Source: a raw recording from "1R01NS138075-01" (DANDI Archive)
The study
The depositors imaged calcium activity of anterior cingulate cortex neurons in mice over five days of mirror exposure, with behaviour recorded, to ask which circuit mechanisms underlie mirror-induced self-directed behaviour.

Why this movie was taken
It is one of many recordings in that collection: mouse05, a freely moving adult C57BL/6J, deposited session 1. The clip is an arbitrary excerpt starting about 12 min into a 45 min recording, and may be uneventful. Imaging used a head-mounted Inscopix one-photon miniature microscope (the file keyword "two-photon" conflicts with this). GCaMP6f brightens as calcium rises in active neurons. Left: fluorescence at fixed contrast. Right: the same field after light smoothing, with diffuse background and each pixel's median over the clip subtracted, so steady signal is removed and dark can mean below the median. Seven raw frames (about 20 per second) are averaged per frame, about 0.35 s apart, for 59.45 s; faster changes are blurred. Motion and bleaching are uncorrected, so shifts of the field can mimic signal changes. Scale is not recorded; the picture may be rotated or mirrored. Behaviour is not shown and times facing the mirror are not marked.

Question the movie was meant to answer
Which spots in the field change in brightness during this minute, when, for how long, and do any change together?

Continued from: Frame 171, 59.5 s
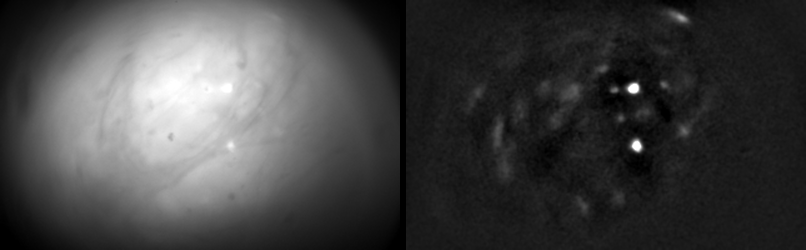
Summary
Anterior cingulate neurons in this mouse fire as a sparse, constantly reshuffled set: most of the stronger sources fire more than once, but with different partners each time. Spikes admit calcium, GCaMP6f brightens, and the signal falls as firing stops and calcium is cleared. Several compact neurons are active at 0 s, but the set turns over within seconds. Two neighbours flare together by 5.9 s; one of them fires again at 10.5 s, as four other sources brighten by 11.2 s. One neuron fires almost alone near 19 s, followed by three neighbours in sequence around 20–21 s. A dispersed set is active near 23–26 s, and central cells pass activity between neighbours at 31–35 s. After a lull near 38.8 s, a group switches on at 39.5–40.6 s, including the neuron of 19 s, and mostly falls silent by 43.4 s, while one far-side neuron keeps firing. Activity narrows around 46–50 s, then rebuilds. From 56 s, two central neurons already active near 20 s, and then a cell beside the vessels, fire strongly; two of these three are still clipped at the end. Signals typically halve in about 0.7 s once they fall; slower fades and glows lasting seconds probably reflect spike trains.

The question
The movie answers this largely. Of 57 clear spots, 36 change more than once, usually for about 1–4 s, some longer. Examples are the compact neuron across the vessels (near 1, 24, 27, 30, 38 and perhaps 59 s), the central-row neuron (19, 41 and 57–59 s) and the far-side neuron (9, 13 and 41–44 s). Some spots change together: the pair near 5.9 s and the groups near 9, 10.5–11.2 and 40 s. The densest, eight onsets within about 1 s at 40 s, still falls within what independently timed cells give in this clip, so common input is not shown. The field moves only slightly, mainly near 9, 18, 27–31 and 43 s. These shifts explain the edges at fixed specks but not the compact cells, nor the broad glows at 9, 18 and 30 s, which may come from a focus change or from neuropil active as the mouse moves. Far-side streaks recur with the same shape while the field is still, so they are fixed sources, probably blurred cells at the rim. Weak or diffuse sources, exact cell counts, true peaks and links to mirror behaviour remain unresolved.

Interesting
1. Neighbouring neurons often fire in turn (2.4–4.2, 25.2–27.3, 32.9–35.3 and 56–57.4 s), but a fixed chain is unlikely. The two central cells fired in one order at 18.5–21 s and the reverse at 55.3–57 s, and such successions were no more frequent than with spot positions shuffled (34 against 27–46). I am confident that the cells are distinct; a weak local influence would escape this minute. The same test over the whole recording, and optogenetic activation of single cells, would settle it.

2. Thin processes fade before their presumed cell bodies (30.8–31.5 and 58.4–59.5 s). They may be dendrites clearing calcium faster. Confidence is moderate to good for the first, where field displacement cannot produce the line. Two-photon imaging of sparsely labelled cells would test continuity and kinetics.

3. A lower-edge source that glows on and off falls dark from about 37 to 52 s, then returns by 54–56 s. The drop also appears in the unsubtracted fluorescence relative to its surroundings, so a real pause of about 15 s is likely, through inhibition or lost drive. The source is broad and may hold more than one cell. Source separation, then interneuron silencing, would test this.

